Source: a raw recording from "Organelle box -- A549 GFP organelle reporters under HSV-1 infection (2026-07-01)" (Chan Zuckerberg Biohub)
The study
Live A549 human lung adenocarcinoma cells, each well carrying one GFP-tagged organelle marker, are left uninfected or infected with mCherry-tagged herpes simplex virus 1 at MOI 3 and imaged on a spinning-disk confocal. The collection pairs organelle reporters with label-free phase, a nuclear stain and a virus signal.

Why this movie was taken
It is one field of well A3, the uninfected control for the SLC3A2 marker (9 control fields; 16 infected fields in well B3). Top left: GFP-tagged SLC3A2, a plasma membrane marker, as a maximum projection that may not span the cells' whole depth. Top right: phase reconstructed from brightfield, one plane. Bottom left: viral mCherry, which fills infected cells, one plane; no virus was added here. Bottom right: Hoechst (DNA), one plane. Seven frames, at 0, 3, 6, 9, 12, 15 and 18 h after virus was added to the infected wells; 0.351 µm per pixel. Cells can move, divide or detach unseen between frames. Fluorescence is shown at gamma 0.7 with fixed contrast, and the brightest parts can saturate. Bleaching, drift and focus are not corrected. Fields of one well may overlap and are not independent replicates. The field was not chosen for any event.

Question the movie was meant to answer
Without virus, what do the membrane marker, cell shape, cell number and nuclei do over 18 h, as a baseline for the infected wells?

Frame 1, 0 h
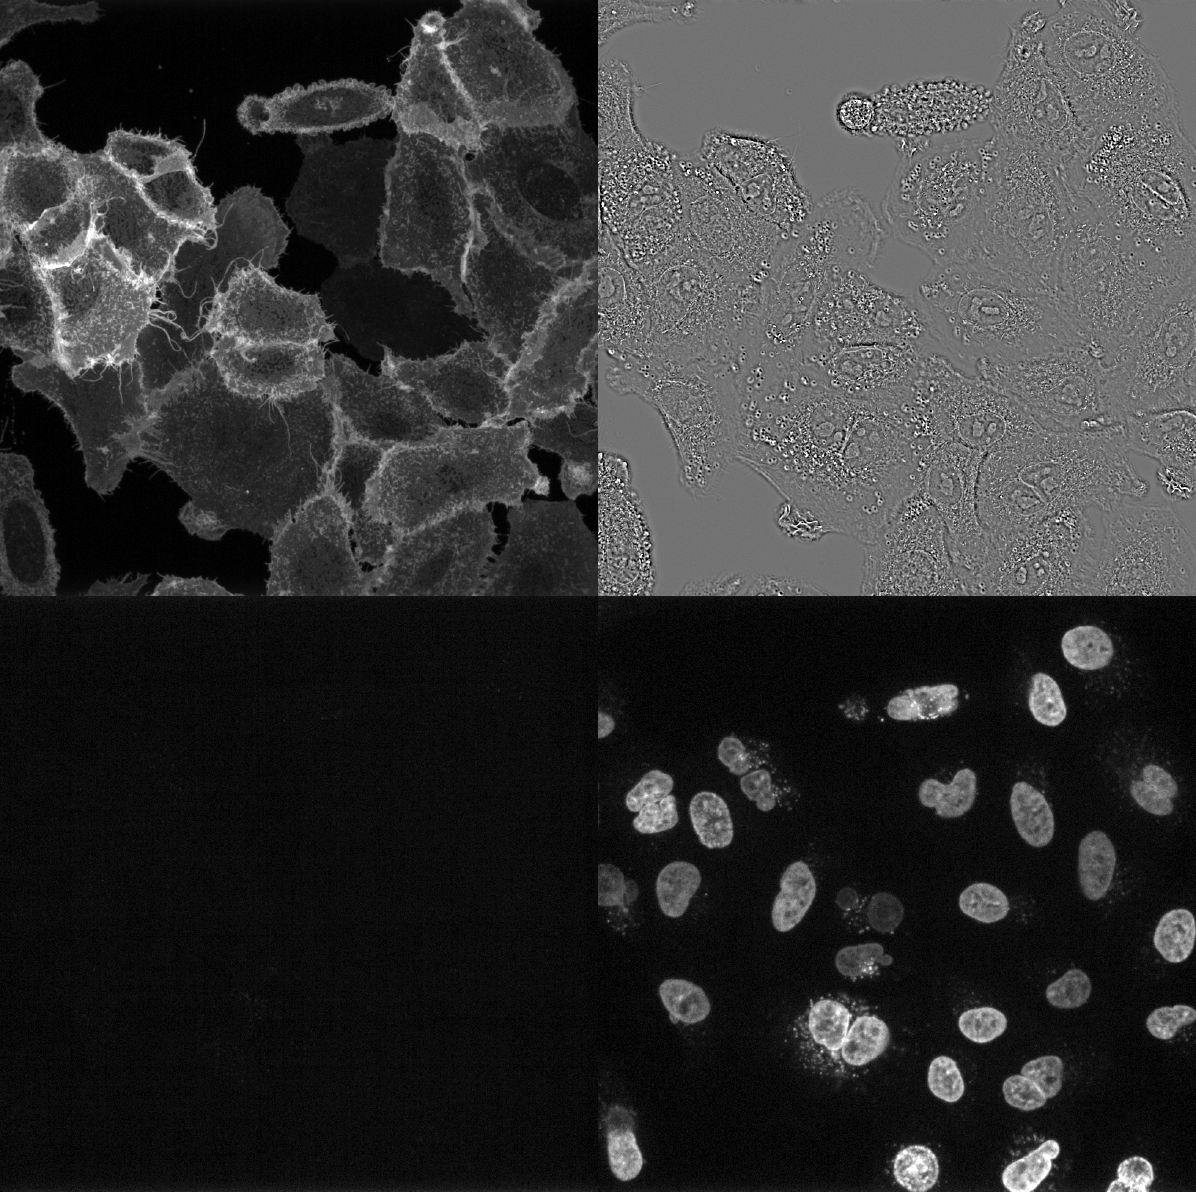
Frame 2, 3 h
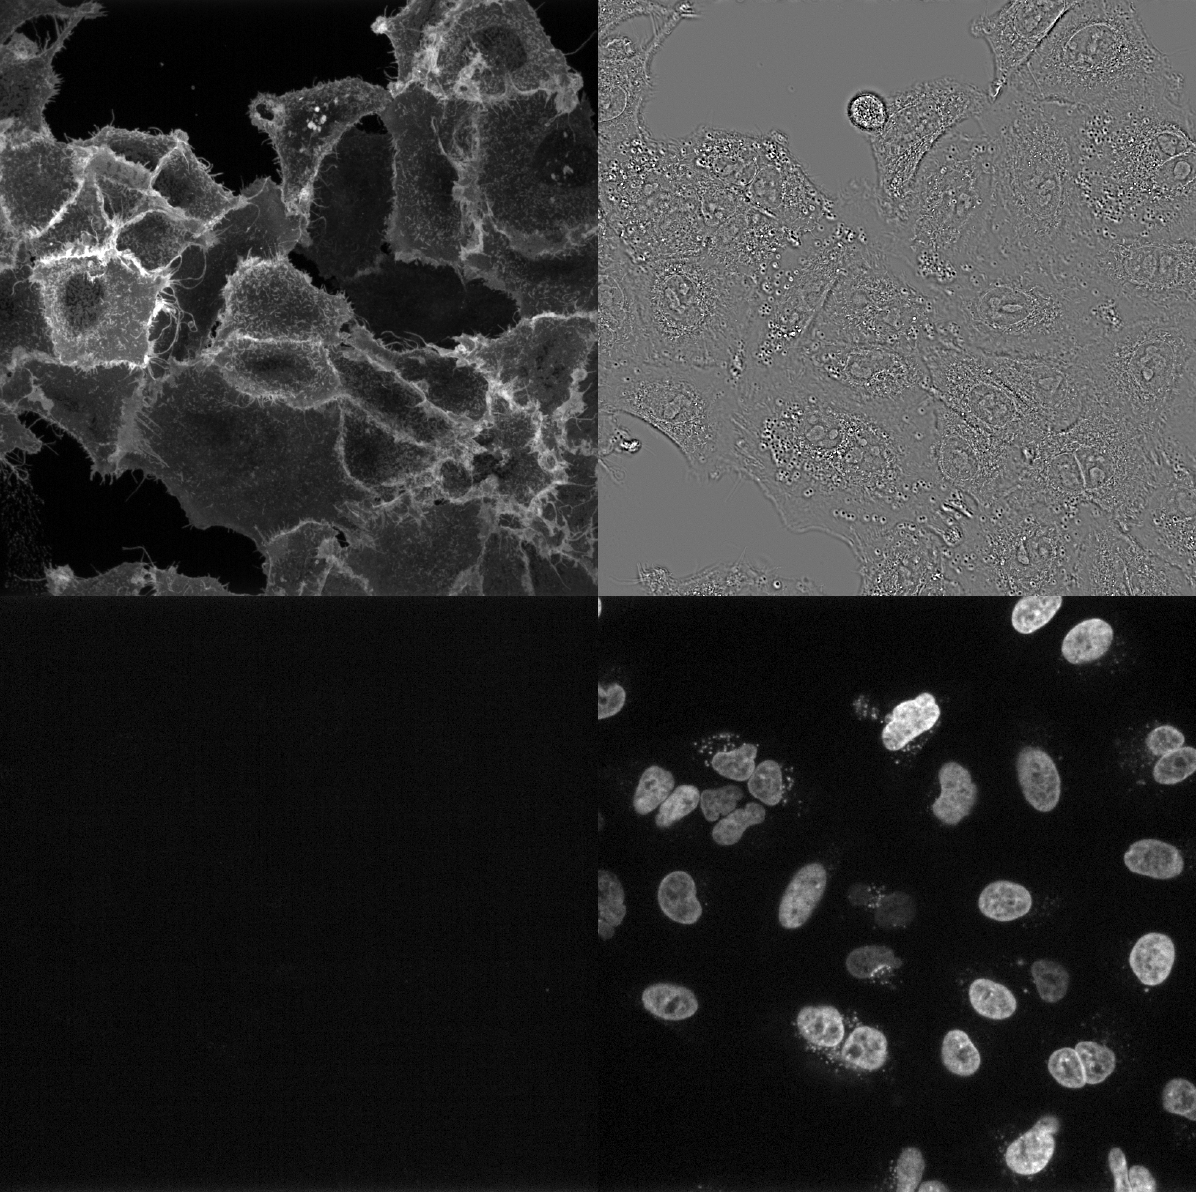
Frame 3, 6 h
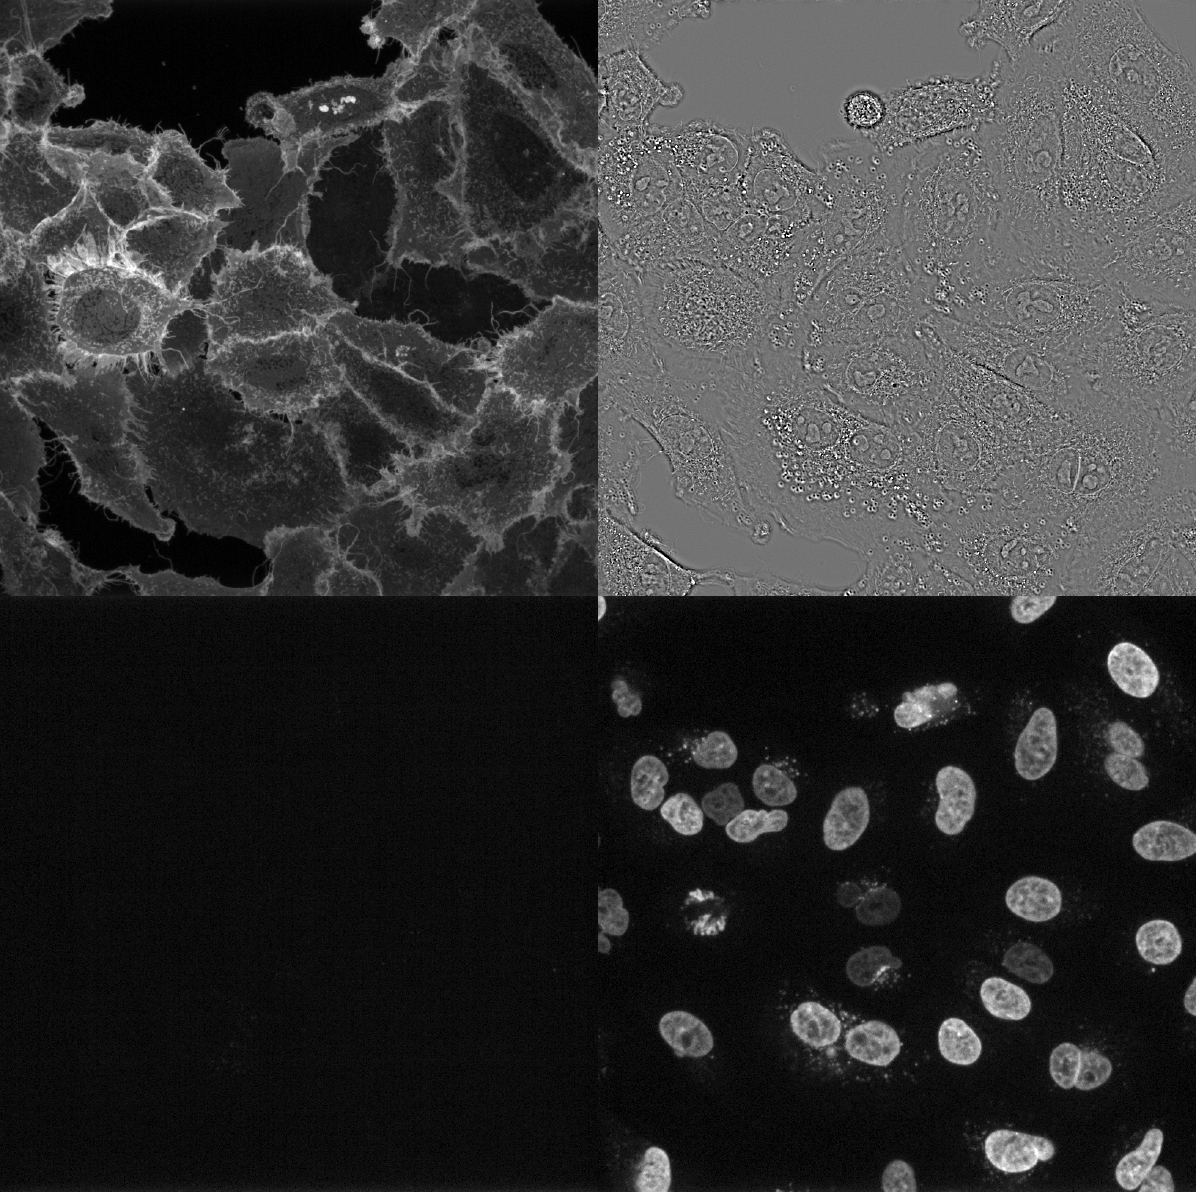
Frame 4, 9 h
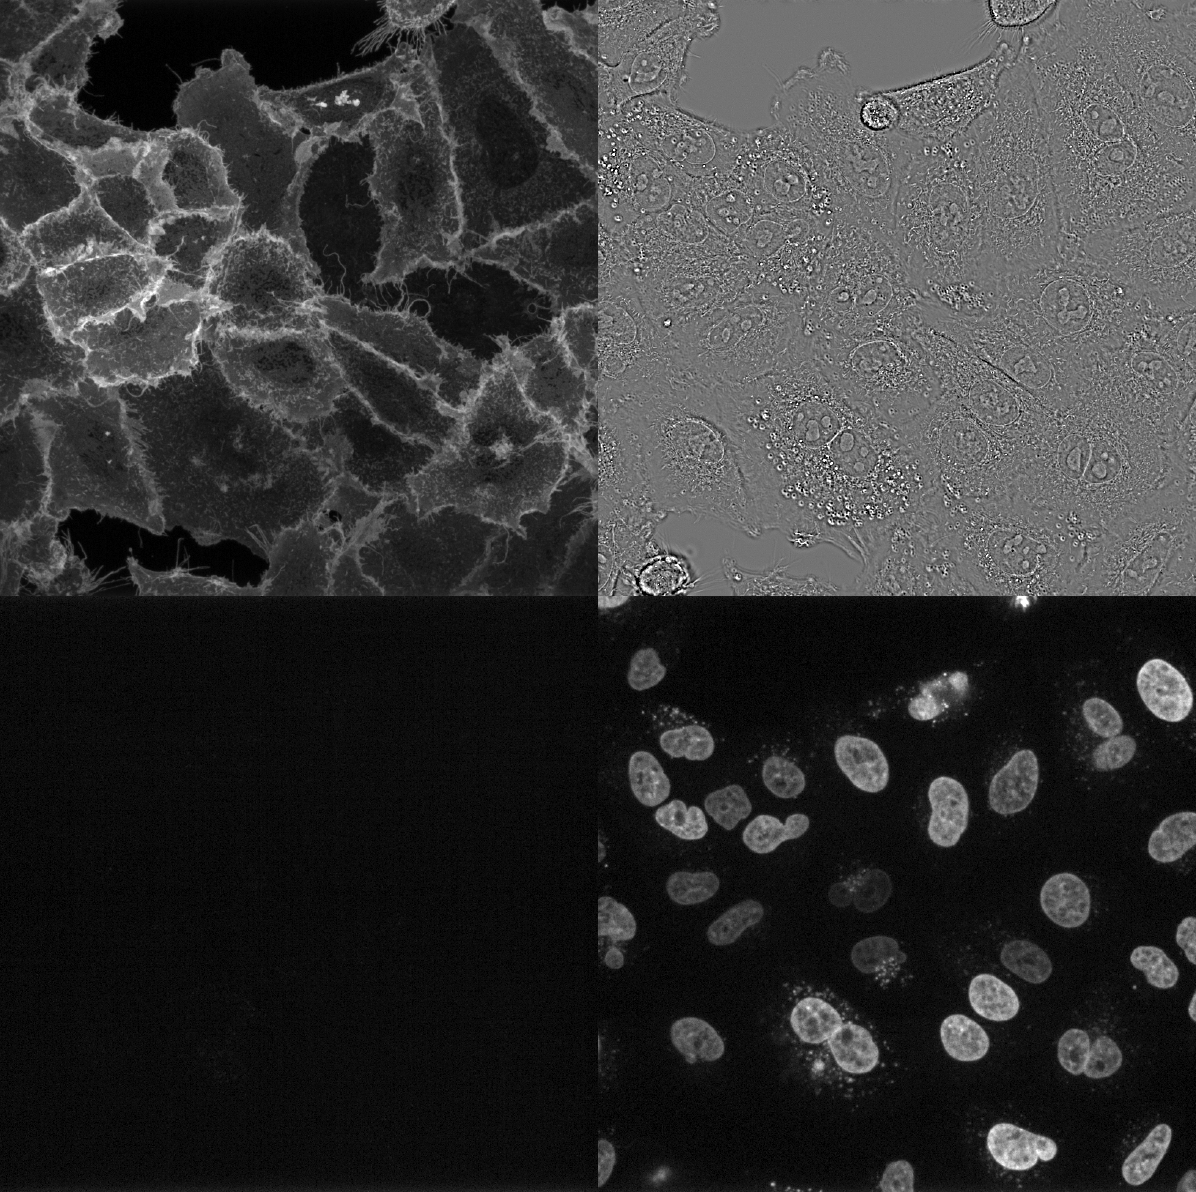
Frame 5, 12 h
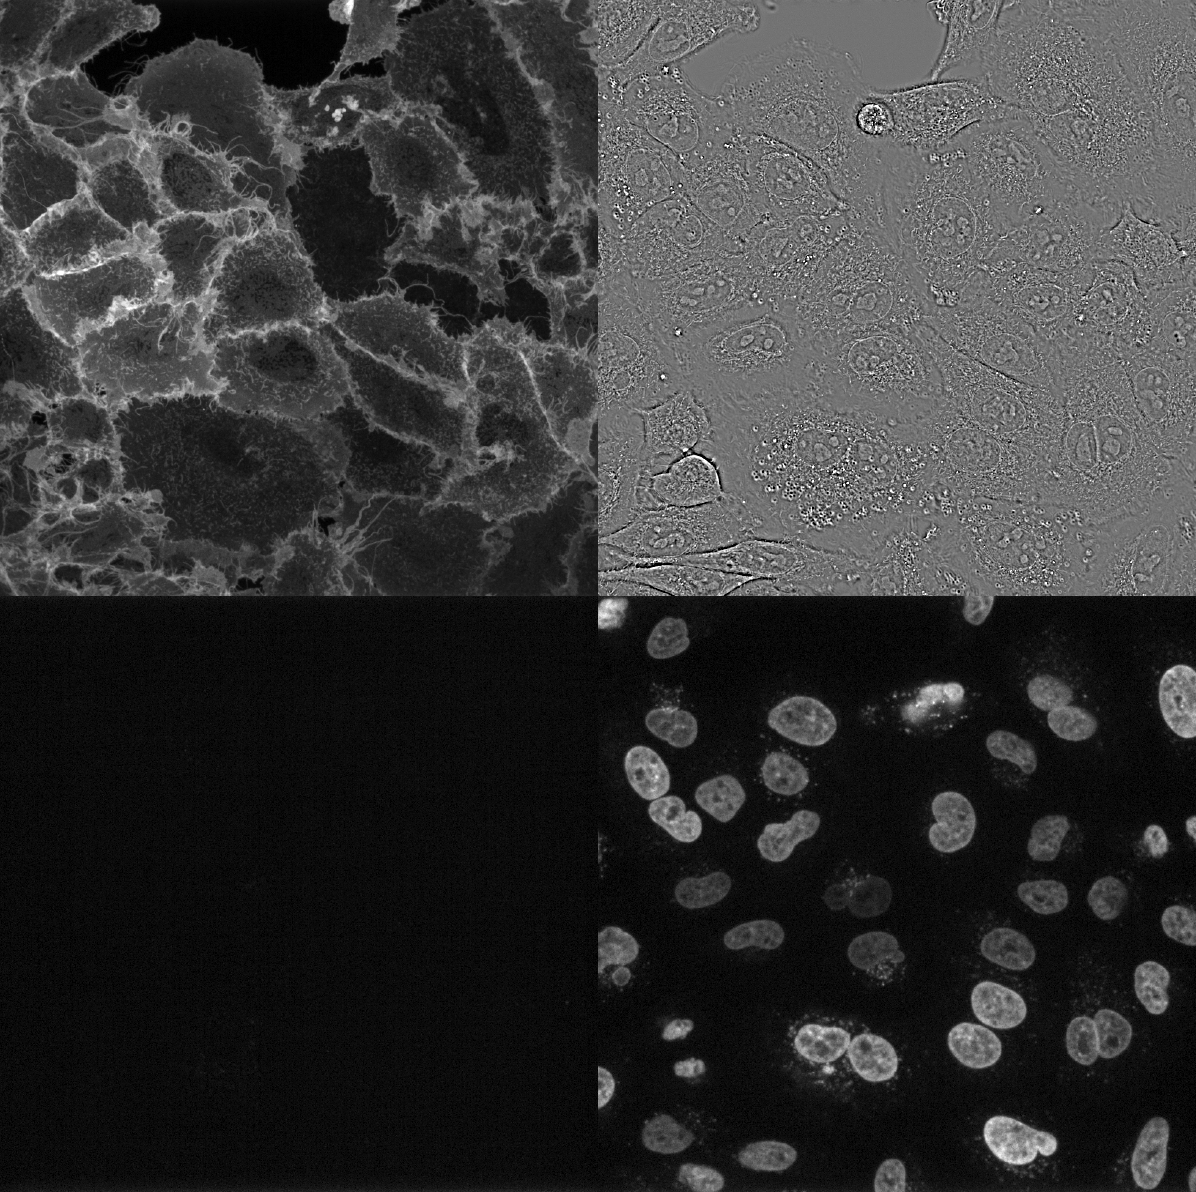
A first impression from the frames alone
Large binucleate cell does not divide while its Hoechst-positive vesicle halo becomes more extensive. Seen: one SLC3A2 outline holds two nuclei at every time point while mononucleate neighbours divide. Its nuclei touch, stand apart at 6 h, then meet again. The Hoechst puncta around them look more widespread at 15-18 h than at 3 h, although nuclear Hoechst does not rise in step. Inference: the cell may be arrested after failed cytokinesis and expanding a lysosomal compartment that traps the dye, a senescence-like state. The combination of persistent binucleation and growing vesicle load is not explained by the background.

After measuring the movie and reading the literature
Two-nucleus cell gathers DNA dye in spots
One large lung cancer cell, uninfected, kept two nuclei for 18 hours while DNA dye in spots around them about doubled, but only some other many-nucleus cells did the same and some one-nucleus cells did too, so the cause is untested and may be ordinary dye trapping.

What cannot be tested comes first: the data contain no lysosome, acidity, arrest or senescence marker, no Hoechst stack and no unstained control. The cause of what follows is open.

In an uninfected field a large flat A549 cell appears to hold two nuclei inside one membrane outline in all seven frames, with no mitotic figure, while other cells divide. The membrane image is a projection, so overlap of two cells is unlikely but not excluded. Hoechst puncta surround the nuclei. Their area is 749 px at 0 h, 610-721 px at 6-12 h, then 1010 and 1558 px at 15 and 18 h. The 127 px at 3 h, the reader's baseline, is the softest frame and overstates the change. From 6 to 18 h sharpness is steady and nuclear Hoechst falls about 17%. Two mononucleate neighbours that do not divide stay low in the same frames. The late rise in this cell is therefore real in the image and not caused by bleaching, saturation or whole-field focus. Its reach hardly grows.

Does binucleation explain it? The counts say no. In this field 2 of 3 binucleate-looking pairs rise; the third peaks at 9 h and then leaves focus. Across four control fields of one well, 3 of 7 multinucleate cells pass a simple rise rule, one of them after an earlier peak, against 4 of 14 mononucleate tracks, one at trivial level. This cell has the largest gain, but it was chosen for its look.

The likeliest account is slow trapping of a weakly basic dye in granules that were already there. Phase granules fill the cell at 0 h and cover a similar area at 18 h, and late Hoechst spots match them weakly. Against this, in the second rising pair the phase granules fade and never match the Hoechst spots. A change of imaged plane inside one cell remains a serious rival, because Hoechst is a single slice. Senescence after failed cytokinesis is neither shown nor excluded: the origin of the two nuclei was not filmed, and 18 h without division is ordinary here.

The record has no paper. The nearest paper opened links large, polynucleate A549 cells to stopped division under staurosporine; others link senescence or drug-induced polyploidy to lysosomes, and one argues binucleation alone does not arrest cells. Only the dye time course in an undrugged binucleate cell is left as new. A full Hoechst stack with LysoTracker or LAMP1 and an unstained control would decide between the readings.

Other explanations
1. Change of imaged plane within a thick granule zone, one Hoechst slice (about 30%). For: dip with softness at 3 h, fluctuation at 0-12 h, late phase registration, non-monotonic halos elsewhere. Against: edge sharpness of this cell constant from 6 to 18 h (0.43-0.46) and two neighbours stay low; a nuclear edge does not fix the granule plane, so it is not excluded.
2. Lysosome growth in an arrested, senescence-like cell after failed cytokinesis, the reader's inference (about 15%). For: large flat binucleate cell, many granules, no division seen. Against: phase granule area about the same at start and end; 18 h is under one typical A549 cycle (established knowledge); two mononucleate cells here also do not divide; origin of binucleation not filmed. Association with multinucleation fails by count: 3 of 7 multinucleate cells pass the rise rule (this cell, P2, A7 right pair) against 4 of 14 mononucleate tracks (main 13, at trivial level; other2 4; other3 4, mitotic at 0 h; other3 5). Early links of main tracks 1 and 2 look unsafe; both are non-risers.
3. Autofluorescent or lamellar-body-like granules (about 5%): untested.

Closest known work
Nearest opened: PMC6199859 (passages): staurosporine makes A549 cells large, flat, polynucleate and almost non-dividing by time-lapse. Same line and morphology; differs in being drug induced, over days, with no Hoechst vesicle time course in the passages read. Left as new: only a per-cell Hoechst puncta time course in an undrugged binucleate A549 cell.
PMC10152146 (passages): senescent fibroblasts gain dysfunctional lysosomes through TFEB/TFE3; not binucleate cells or Hoechst.
PMC13455339 (passages): paclitaxel-induced polyploid giant breast/ovarian cancer cells have raised LAMP1; different cells, no such time course.
PMC554097 (passages): argues failed cytokinesis does not itself arrest cells.
PMC11468280 (word search): long live imaging with Hoechst; no passage on lysosomal puncta returned.
Not opened: PMC5923373 (tumour lines contain dormant multinucleate cells); PMC7674423 (Hoechst is protonatable).

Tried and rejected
Field-wide focus or bleaching as the cause of the late rise: rejected by constant sharpness and flat neighbours. A general rule that multinucleate cells gain puncta and mononucleate cells do not: tested in a check and rejected by count. Claim that non-dividers as a class stay flat: dropped, only two hand-placed cells. First segmentation merged nuclei and halo, redone. Automatic track 'other2 7' proved to be half of a pair and was removed from the mononucleate count. SLC3A2-GFP puncta do not correlate with Hoechst spots above shifted controls (whose final overlay failed after the numbers printed).
Processing: Hoechst is one slice, not a projection or average; plane choice could create or hide puncta. Gamma was inverted approximately and the black point is unknown; saturated pixels fall from 371 to about 1, so saturation does not create the rise. The membrane view is a maximum projection, so one outline could hide two overlapping cells; phase shows two adjacent nuclei in one granule field, which favours one cell without proving it.

